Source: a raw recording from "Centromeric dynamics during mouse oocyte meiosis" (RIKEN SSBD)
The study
A collection of confocal time-lapses of mouse oocytes in meiosis, made to follow SUMO, PIAS ligases, Sgo2 and PP2A at centromeres, and centromeric cohesion.

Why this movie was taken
It is one of several recordings of oocytes expressing PP2A-B56-mNeonGreen (green: where this phosphatase fusion is). Magenta is H2B-mCherry (chromosomes). One oocyte, one merged panel, 30 µm field, 0.068 µm per pixel. Each frame is a maximum projection of 10 planes 2.7 µm apart, so depth is lost and objects at different heights overlap. 234 frames, about 4.3 min apart, 0 to 1002 min; zero is the first frame, and the stage there is not recorded. The B56 isoform, strain and any treatment are not stated. Jumps of the whole field are probably the microscope re-centring. Images are smoothed, gamma 0.8, with one fixed contrast per channel set for this movie alone, so a weak green channel may show mostly background, and brightness cannot be compared with other movies. Bleaching is uncorrected. No particular event is guaranteed.

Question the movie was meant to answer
Where is PP2A-B56 relative to the chromosomes during oocyte meiosis, and do its place and amount change over time?

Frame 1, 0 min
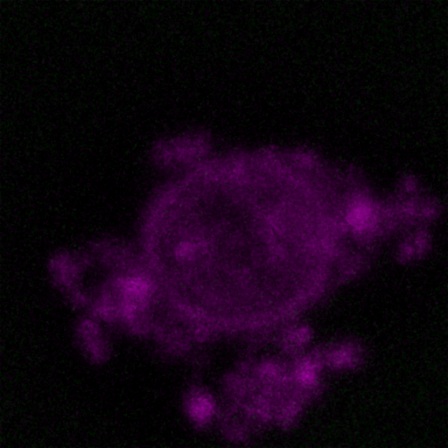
The oocyte appears to be still in prophase I arrest, with its chromatin gathered around the nucleolus inside an intact germinal vesicle. H2B-mCherry outlines a rounded body about 13 µm across, with a dim interior that probably shows chromatin lying over and under it in the projection. Denser clumps around it are probably chromocentres, where pericentromeric heterochromatin clusters, along with lengths of bivalent chromatin. This resembles the "surrounded nucleolus" arrangement of fully grown, meiotically competent oocytes. No individual condensed bivalents are resolved, and the nuclear envelope is not labelled, so the stage is inferred mainly from chromatin.

From other work, resumption of meiosis brings envelope breakdown, chromosome condensation and spindle assembly. At anaphase I, separase cleaves Rec8 cohesin along chromosome arms, separating homologs. Sgo2 recruits PP2A-B56 to the centromere region, where it keeps Rec8 resistant to separase, so sister chromatids stay joined until meiosis II (PMC7072534). B56 also binds BubR1 at kinetochores, helping to stabilise microtubule attachments.

The movie asks when and where B56-mNeonGreen joins the chromosomes. At present none is enriched on chromatin. The nuclear region is in fact darker than the faint cytoplasm around it, so the fusion is already present at low level and probably kept out of the nucleus. That fits an intact envelope.

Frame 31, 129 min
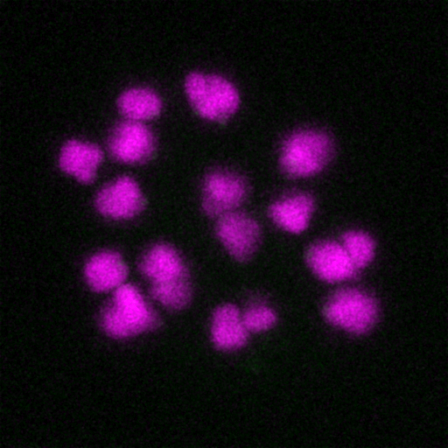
The oocyte has resumed meiosis and entered prometaphase I. PP2A-B56-mNeonGreen itself reports the germinal vesicle breaking down: it is shut out of the nucleus until 9 min, labels the nucleolus at 13 min, and at 17 min fills a sharply edged oval about 26 by 22 µm, brighter than the cytoplasm and brightest in the nucleolus. By 22 min that edge has blurred and the signal is dispersing. The envelope probably becomes leaky first and then disassembles as CDK1 activity rises. In the same few minutes the chromatin shell around the nucleolus collapses into a compact mass, and H2B-mCherry brightens as it packs, though continuing expression could add to it.

Lumpy bodies emerge by 43 min, and the clump opens into distinct ones by 65 to 86 min. About 18 can now be distinguished, many two-lobed, fitting the mouse's 20 bivalents given overlap. They have dispersed across about 20 µm, probably on the surface of a growing microtubule ball, as known from other mouse oocytes without centrosomes, but microtubules are unlabelled. No metaphase plate has formed.

B56-mNeonGreen begins to mark chromosomes once they individualise. Small foci at bivalent edges are rare until about 73 min, number about 16 by 90 min and become brighter by 129 min, with almost none in the surrounding cytoplasm. Telocentric centromeres sit at such tips, so this is probably early recruitment by Sgo2 or BubR1, over an hour after envelope loss.

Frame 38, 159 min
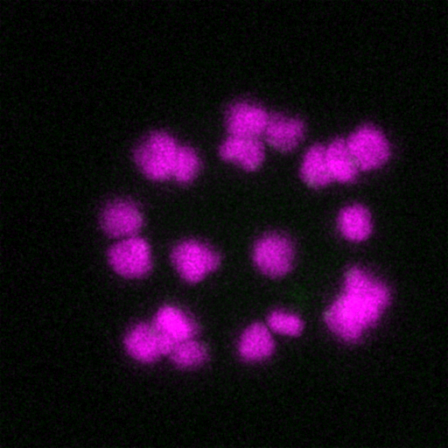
The oocyte remains in prometaphase I, and its bivalents are still rearranging rather than congressing to a plate. One bivalent near the middle shifts about 2 µm in roughly 5 min (146 to 151 min) to join two others at the edge, and neighbours gather there into clusters of two or three. This leaves a wider chromatin-free interior, with two bivalents still projected inside it. Their span stays close to 19 µm, so the set is reshuffling more than expanding.

Sliding along the outside of a microtubule mass would explain this, with motors such as kinesins probably pushing arms outward while kinetochore attachments are still unstable. In other mouse oocytes, bivalents form a "prometaphase belt" around the early spindle before biorienting. This could be such a belt viewed near its axis, or a spherical shell, since depth is lost.

B56-mNeonGreen foci keep strengthening at bivalent edges: about 24 now stand out on chromosomes, against two or three in the surrounding cytoplasm, and several form close pairs. This fits continued loading at centromeres or kinetochores while attachments are being sorted. A separate soft patch also lies beside the bivalents, off chromatin, possibly microtubule-organizing material.

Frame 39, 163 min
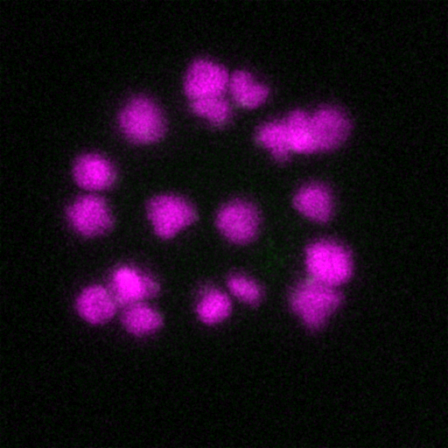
The oocyte is still in prometaphase I, and its bivalents make small local moves around an arrangement of unchanged size. The whole set shifts together by about 3 µm, which may be re-centring or spindle drift. Beyond that, most bivalents move only about 1 µm and the span stays near 19 µm. A two-lobed group at one edge now projects as a single round body, while a clump on the opposite side resolves into two. Rotation or sliding in depth would explain both, so neither shows fusion or homolog separation. Bivalents on opposite flanks shift in opposite senses, hinting at a slight turn of the microtubule mass. Two remain in the interior, with no plate forming.

B56-mNeonGreen foci remain on many bivalents, mostly at their edges, with no clear change in this one interval, so the centromeric pool looks stable over minutes. The soft patch beside the bivalents recurs and keeps its place among them. That makes it a real structure rather than noise, perhaps spindle-associated, though autofluorescence could also explain it.

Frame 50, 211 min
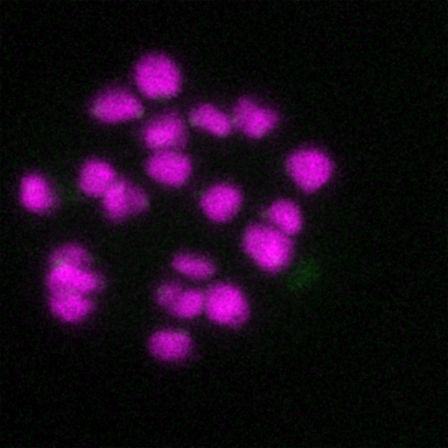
The oocyte is still in prometaphase I, with bivalents changing neighbours and no metaphase plate forming. Bivalents pair, separate and cross the formerly open middle, and by 211 min the ring-like layout has broken into an irregular scatter about 21 µm across. Motors acting on unstable kinetochore attachments probably drive this, while turning of the whole microtubule mass could add to the apparent mixing in projection.

B56-mNeonGreen is accumulating at centromeres. About 30 foci stand out on the chromosomes at 168 min and 37 by 185 to 194 min, approaching the 40 expected if each of the 20 bivalents carries a fused sister pair at either end. They grow brighter as well as more numerous, and many sit at tips, where telocentric centromeres lie. Recruitment by Sgo2 or BubR1 would fit, and neither is labelled.

The soft patch among the bivalents becomes a discrete body about 2 µm wide, lying just outside them after about 194 min, and brightens to 211 min. A second, fainter patch is visible across the set from about 202 to 211 min. Two patches on opposite sides favour microtubule-organizing material over a single stray aggregate or autofluorescent body, though identity is unproven.

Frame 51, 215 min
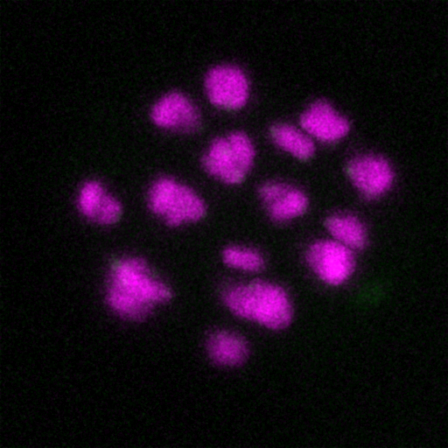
The oocyte is still in prometaphase I, its bivalents rearranging locally with no plate. The whole set shifts together by about 4 µm, probably re-centring or bulk movement of the spindle. Once that is discounted, most bivalents have moved 1 µm or less and the set still spans about 21 µm. Two upper bivalents, about 2.4 µm apart before, now overlap as one lobed clump, and a neighbouring round one shows a second, dimmer lobe. Sliding or tilting on weak attachments would explain both, so neither implies fusion or homolog separation.

B56-mNeonGreen foci persist at the ends of many bivalents. Signal recurs at the same end of the same elongated bivalent and on the same side of several others, which favours a bound phosphatase pool over noise. The brighter separate patch persists but looks fainter, still beside the same bivalents, and its partner across the set is hard to see, so both may be drifting through the imaged depth.

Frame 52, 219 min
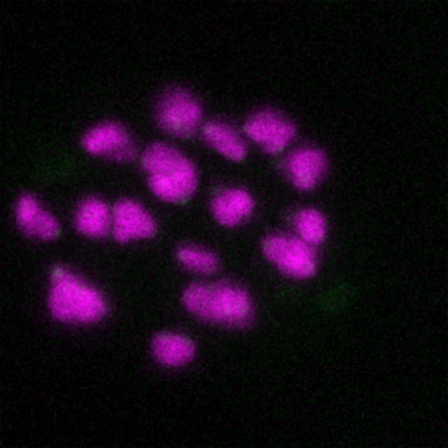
The oocyte remains in prometaphase I, still without a plate. Its whole chromosome set shifts about 3.5 µm, as in the last interval, so re-centring or spindle drift is likely. Beneath that shift, one flank moves down and the other up by roughly 1 µm, fitting a slight turn of the microtubule mass. The upper bivalents also move inward, shortening the set by about 1.5 µm on that axis. Tilting in depth could mimic this, so it is not yet evidence of congression. A broad clump beside the middle now resolves into two bodies about 2.7 µm apart, most simply two overlapping bivalents sliding apart, since homologs elsewhere show no coordinated separation.

B56-mNeonGreen foci remain at many bivalent tips, brightest at the same tip of the large lower cluster, consistent with a lasting centromeric pool. The brighter separate patch persists, and the fainter one is visible again about 20 µm away on the opposite side of the set. Both could be microtubule-organizing material gathering into nascent poles, but no spindle is labelled.

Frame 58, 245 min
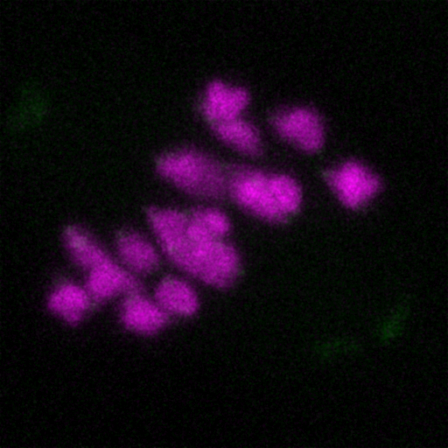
The oocyte is building a bipolar spindle, and its bivalents are beginning to congress toward an equatorial band. From about 232 min the scatter compacts progressively: its width drops from roughly 14 to 10 µm (between chromosome centres), and it becomes an oblique belt about 20 µm long. Several bivalents turn lozenge-shaped or tapered, with ends toward one or other flank. This suggests kinetochore tension toward opposite poles, though tilt may contribute. The belt is still broad and oblique to the presumed axis, with outliers, so this is not metaphase.

The faint B56-mNeonGreen patches now lie on opposite sides of the belt, moving apart from about 20 to 26–28 µm while one side resolves into two. This favours spindle-pole or microtubule-organizing material over the unrelated autofluorescent body I considered, with motors such as kinesin-5 probably pushing the poles apart. B56-mNeonGreen foci stay on the chromosomes, many at the tapered ends, as expected for centromeres being drawn toward the poles.

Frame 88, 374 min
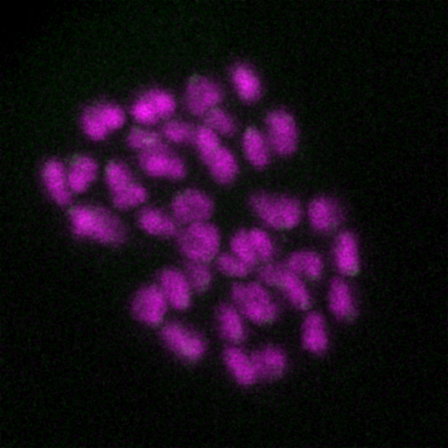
The oocyte has entered anaphase I, splitting its bivalents into homologs. Through about 310 min the bivalents align into an oblique band about 20 µm long, many stretched across it, as expected when homologs are pulled toward opposite poles. The band then loosens, perhaps partly by tilting, but through 366 min still holds about 18 to 20 large bodies. At 370 min many are drawn into long parallel rods, and by 374 min there are roughly 35 to 40 smaller, dimmer ones, matching the 40 expected after 20 bivalents split. They form two similar sets about 11 µm apart along the presumed spindle axis. So abrupt and shared a split fits separase, activated by the APC/C, cleaving arm Rec8.

B56-mNeonGreen accumulates on the chromosomes throughout metaphase: its signal relative to H2B-mCherry about doubles between 245 and 353–370 min. Foci sit at poleward tips of stretched bivalents, where centromeres lie, with weaker signal along the chromosomes. The pool is therefore near its highest just before separase acts, as protecting centromeric cohesion would require. Foci remain on many separated homologs at 374 min. The pole patches spread into thin arcs about 27 µm apart, weaken after 310 min and leave only traces by about 366 min.

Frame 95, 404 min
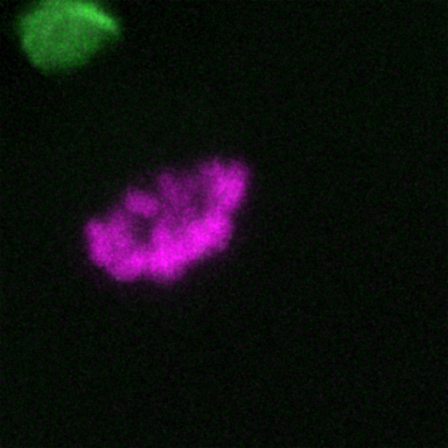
The oocyte has carried out anaphase I, and its midzone is now narrowing, as expected during first polar body extrusion. The sets are about 11 µm apart at 374 min and at least 26 µm by 387 min. Each then packs into a dense mass; the one now in view, the partner of the set followed first, has a holed, lobed rosette shape.

PP2A-B56-mNeonGreen appears in the midzone by 378 min as scattered patches, too fast for new synthesis, so relocation is likelier. The patches flatten into a disc seen almost edge-on, about 17 µm wide at 387 min, which narrows to about 7 µm by 400 to 404 min as it brightens and its patches merge. A closing cytokinetic ring probably bundles the central spindle, though no membrane is labelled. In somatic cells B56 binds the kinesin KIF4A, released from chromosomes, to regulate the anaphase central spindle (PMC7108865).

The chromosomes meanwhile lose B56. Sparse foci still mark them from 378 to 387 min, but signal relative to H2B-mCherry falls to about half its metaphase level by 396 min, and only faint diffuse signal remains by 404 min. Centromeric phosphatase is therefore strongly reduced after homologs part; a weak protective pool could remain.

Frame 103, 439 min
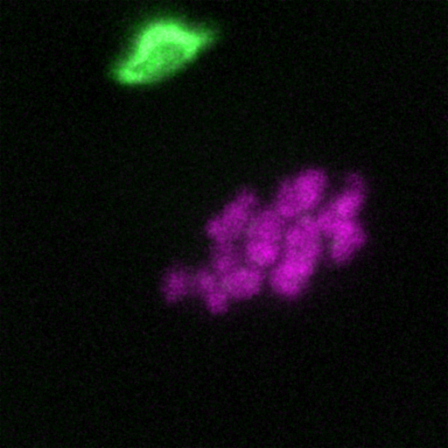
The egg-spindle chromosome set is probably leaving telophase I and entering meiosis II: the packed rosette holds its shape until about 421 min, then loosens, mostly between 426 and 439 min. About a dozen short bodies are now distinguishable across roughly 14 µm, probably the 20 dyads with overlap. They stay condensed and form no round nucleus, fitting rising CDK1 activity without an interphase.

PP2A-B56-mNeonGreen concentrates in what is probably the midbody, brightening sharply by 409 min and compacting into a curved cap about 7 µm long, so the narrowing I described has largely stopped. At 409 min the partner set appears at the edge beyond it, placing the cap roughly midway. Its bulge faces that partner. In other mouse oocytes the meiotic midbody cap, which contains centralspindlin, always bulges toward the polar body (PMC10654508), so the set in view is probably the egg's, although no membrane is labelled.

B56 returns to the chromosomes as they individualise. Signal is faint and even through about 421 min, then breaks into small foci by 434 to 439 min on many of the bodies. This is probably reloading at centromeres, where it could protect the remaining cohesion.

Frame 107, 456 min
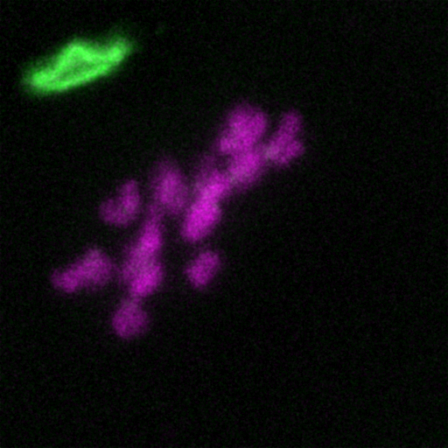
The egg-side chromosomes have entered prometaphase II, and a second spindle is probably spreading and aligning them. The loose cluster lengthens from about 16 to 20 µm, mostly after 447 min, and by 456 min much of it narrows sharply into an oblique band with several outliers. About ten condensed bodies are visible, fewer than the 20 dyads expected, so many overlap. The band also turns about 20° relative to the midbody cap. Dyads capturing microtubules from opposite poles would explain this, although tilt in projection could contribute; no spindle is labelled, and this is not yet metaphase II.

PP2A-B56-mNeonGreen stays concentrated in the cap, which remains about 7 µm long but thins and resolves into a straight base and a peaked outer edge, so the midbody is being remodelled while no longer narrowing.

B56 foci now lie on most of the visible chromosomes, not only the outermost ones, and signal relative to H2B-mCherry is higher than at 439 min. The fusion is evidently reloading while the midbody pool is still bright. That fits centromeric B56, which could protect sister cohesion until anaphase II.

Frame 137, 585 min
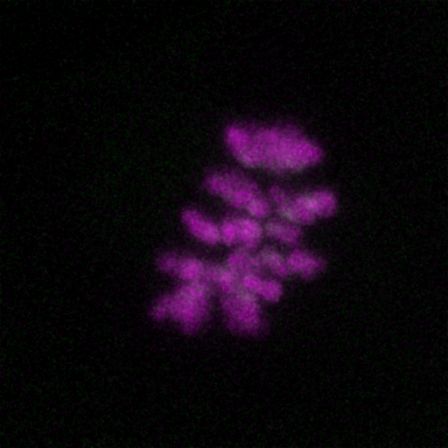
The egg is in prometaphase II. Its dyads spread into a rosette, which then narrows as the second spindle organises them. The band I read as alignment at 456 min did not last: it has broken up by 477 min, so it was transient or a ring seen nearly edge-on. By 542 min about 20 separate H2B-mCherry bodies, the expected dyad number, lie in a ring about 16 µm across with several inside, many pointing outward. Kinetochores gathered around the spindle with arms pushed outward, probably by chromokinesins, would explain this. By 585 min the set is an oblique band, its dyads lying mostly crosswise. This could be congression, the rosette turning side-on, or both; sisters show no coordinated separation.

PP2A-B56-mNeonGreen on the dyads more than doubles relative to H2B-mCherry between 460 and 585 min. At 542 min it lies toward the inward-facing end of every well-separated outer dyad, and by 585 min nearer the band's middle. With telocentric chromosomes this fits centromeric B56, which could protect the remaining cohesion. The midbody cap leaves the field by 477 min while still bright at the edge, so no disassembly is shown; in other mouse oocytes midbody remnants keep centralspindlin into metaphase II (PMC10654508).

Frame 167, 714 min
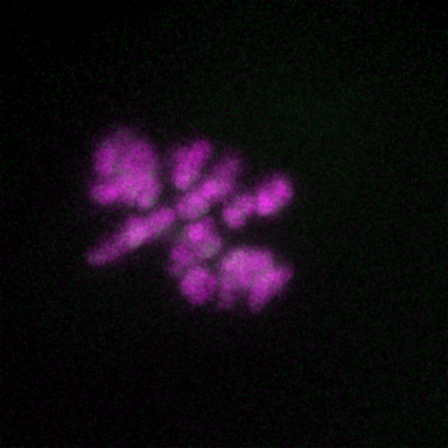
The egg aligns its dyads into a metaphase II-like plate, but the plate broadens late in the interval. Between 585 and 606 min the band narrows from about 9 to 7 µm and reaches 5.5–6 µm by 675 min, while its length stays near 14–15 µm, and it remains a compact bar until about 688 min. That favours real congression, left open at 585 min. The bar's angle swings, so the spindle or whole egg probably turns. Arrest by Emi2 restraining the APC/C would be expected here.

After about 690 min the bar broadens, and by 714 min it is an irregular scatter about 13–14 µm across. Its long dimension hardly changes, as expected if the plate is tilting toward a face-on view, although lost alignment could contribute. No two sister sets form, so it is not anaphase II. One tapered body about 6–7 µm long may be a dyad with sister arms stretched in opposite directions.

PP2A-B56-mNeonGreen keeps rising on the dyads, by roughly half above its 585 min level by 714 min. It is strongest near the middle of the plate and of that tapered body, fitting pericentromeric phosphatase where sisters remain joined, with weaker signal along the arms.

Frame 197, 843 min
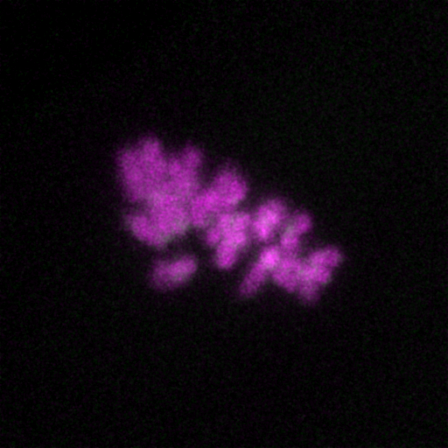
The egg remains in meiosis II, with its dyads drawing back toward a plate but not reaching a compact one. The layout stays broad until about 804 min, roughly 15 by 10–12 µm, and near 740 min opens into a ring with many dyads radiating from it. It then narrows into an oblique band up to 18 µm long, with one end still wide. Many dyads lie parallel and crosswise to this band by 821 min, as expected if sister kinetochores pull toward opposite poles. A plate turning face-on and back would give just this sequence, with its long dimension little changed, so tilt probably accounts for most of the earlier loosening. The band is still longer and more irregular than the earlier bar, so alignment may also be poorer.

A tapered body recurs on one flank until 821 min; by 843 min a short body, about 3 µm long, lies apart there. It could be a misaligned dyad or a prematurely separated sister, but continuity is uncertain. No two sets form, fitting sustained arrest.

PP2A-B56-mNeonGreen stays on the dyads, often strongest near their middles, and on the separate short body too. It still rises slightly, but hardly faster than H2B-mCherry, so recruitment is close to a plateau.

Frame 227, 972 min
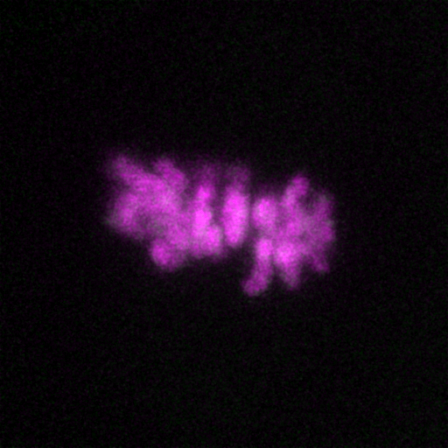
The egg is holding its dyads in a broad, metaphase II-like plate while its second spindle, or the whole egg, turns. The band shortens unevenly from about 18 to 15 µm and swings by roughly 30°, mostly after 886 min, but stays about 6-9 µm wide, never regaining the compact bar seen before 688 min. Many rod-like dyads lie side by side across it, some 5-7 µm long, as expected if joined sister kinetochores are pulled toward opposite poles with arms trailing along the spindle. No two sets move apart, so sustained cytostatic arrest still fits.

The isolated short body no longer stands apart by 864 min. A similar one projects from the same flank at 907 min, carrying clear B56, then lies at the plate edge by 929 min. If it is the same body, a poorly aligned dyad is likelier than a lost sister.

PP2A-B56-mNeonGreen is maintained on the chromosomes, with mild enrichment along the plate's midline. Individual foci are harder to separate by 972 min, but the total chromosomal signal is higher than at 843 min, in step with H2B-mCherry. Overlap of dyads, rather than loss of phosphatase or bleaching, explains the less distinct foci.

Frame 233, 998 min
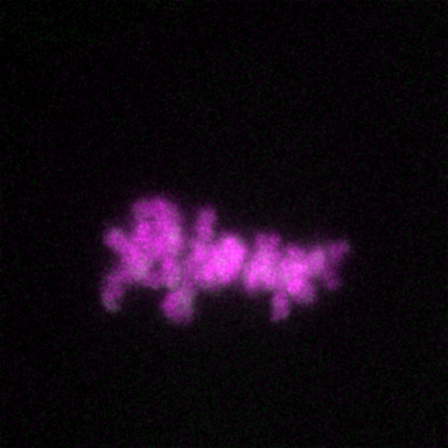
The egg is still holding its dyads at metaphase II, and alignment improves along only part of the plate. One half tightens from about 8 to 5-6 µm wide, with a core near 4 µm, while the other stays about 8-9 µm wide and irregular. Overall length grows slightly, from about 15 to 16-17 µm. Dyads balanced between opposite poles could form the tighter part, with weaker attachments or a twisted, tilted plate keeping the other end broad.

Several arms project from the same flank throughout. The longest reaches about 3 µm out by 989-993 min, then shortens by 998 min as a neighbouring body becomes more rounded on a narrow neck. Flexing or tilting arms explain this better than sister separation, since nothing detaches and no two sets form. The set's shift of about 3 µm after 993 min is collective, so probably spindle drift or re-centring.

PP2A-B56-mNeonGreen signal on the chromosomes is among the highest recorded so far, spread through the plate and onto projecting bodies. Dyads overlap too much to place individual centromeres, but the level shows that the pool survives hours of arrest.

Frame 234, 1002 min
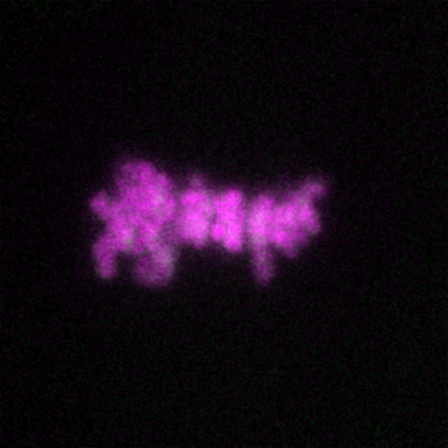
The egg is still holding its dyads at metaphase II as the recording ends, and the better-aligned half of the plate becomes more orderly. Its dyads now resolve as side-by-side blocks with narrow gaps, mostly about 4 µm deep, as expected if joined sister kinetochores are pulled toward opposite poles. The arm that stood about 2 µm out from the middle shrinks to a faint nub, through flexing, tilting or being drawn in. The other half stays about 8 µm wide. The whole set shifts about 3 µm with a turn of only a few degrees, so re-centring or spindle drift is likely. No two sister sets form, fitting continued cytostatic arrest.

One rod about 5-6 µm long crosses the plate, with PP2A-B56-mNeonGreen signal strongest near its middle. That fits phosphatase at the pericentromere protecting sister cohesion, although overlapping dyads could look similar. Elsewhere the fusion covers the plate at the same level as in the previous frame, so it remains bound to the end of the recording.

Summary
Oocytes complete meiosis by releasing cohesin in two steps. Separase cleaves arm Rec8 at anaphase I, while, as known from other work, Sgo2-bound PP2A-B56 protects pericentromeric Rec8 until meiosis II (PMC7072534).

This oocyte began in probable prophase I arrest, with chromatin around the nucleolus and PP2A-B56-mNeonGreen kept out of the nucleus. The fusion entered the nucleolus at 13 min, filled the nucleus at 17 min and dispersed from 22 min as the chromatin collapsed, so the envelope broke down then. Bivalents resolved by 65–86 min, then moved about for over two hours without forming a plate, probably on weak attachments around a microtubule mass. From about 232 min they congressed as a spindle apparently became bipolar.

Bivalents stretched at 370 min, were split by 374 min, and the two sets were at least 26 µm apart by 387 min. The midzone narrowed until about 404 min, consistent with polar body extrusion, although no membrane was labelled. One set, probably the egg's, loosened by 439 min without forming a nucleus. About 20 dyads were visible at 542 min. They formed a compact plate from about 606 to 688 min, which then broadened, probably by tilting face-on, and partly narrowed again by 1002 min. No anaphase II occurred, consistent with cytostatic arrest.

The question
Yes: both place and amount change. PP2A-B56-mNeonGreen is excluded from the nucleus, then enters at envelope breakdown. Foci at bivalent edges are rare until about 73 min, number about 16 at 90 min and 37 by 185–194 min, near the 40 centromere pairs expected, and sit at poleward tips in metaphase. Chromosomal signal relative to H2B-mCherry rises about fivefold from 73–90 to 353–370 min.

It falls by more than half between 370 and 409 min as the fusion concentrates in the midzone and probable midbody, which stays bright until it leaves the field at about 473 min. Foci return by 434–439 min. At 542 min signal lies at inward dyad ends, and later near plate and rod middles. It climbs to about six times the telophase level and more than twice that of metaphase I, nearing a plateau after about 714 min. Two sibling recordings show the same fall and rise.

Bleed-through from H2B-mCherry cannot explain the rise, since telophase chromosomes are as bright in H2B but have little B56. Continuing expression of the fusion could contribute. No centromere is labelled, and overlap in projection hides single centromeres in the late plate.

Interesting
1. PP2A-B56 is far stronger at the midzone and midbody than on any chromosome. It may oppose mitotic kinases at the central spindle, as its binding to KIF4A does in somatic cells (PMC7108865). I am confident of the accumulation, less of its function. Staining endogenous B56 would exclude overexpression; mutating its LxxIxE-binding pocket would test recruitment.

2. A soft patch among the bivalents from about 159 min gains a partner across the set by 202–211 min. They reach 26–28 µm apart by 245 min, spread into arcs and weaken after 310 min. They could be acentriolar microtubule-organizing material carrying B56. I am fairly sure they are spindle-related. Pericentrin co-imaging would test this.

3. B56 on chromosomes rises well above its metaphase I level during metaphase II arrest, when cohesion must hold until fertilization. I am confident of the rise, unsure whether it reflects more Sgo2 or BubR1 sites, more fusion protein, or spread along chromatid arms. Kinetochore and Sgo2 labelling, with quantified total fusion, would separate these.

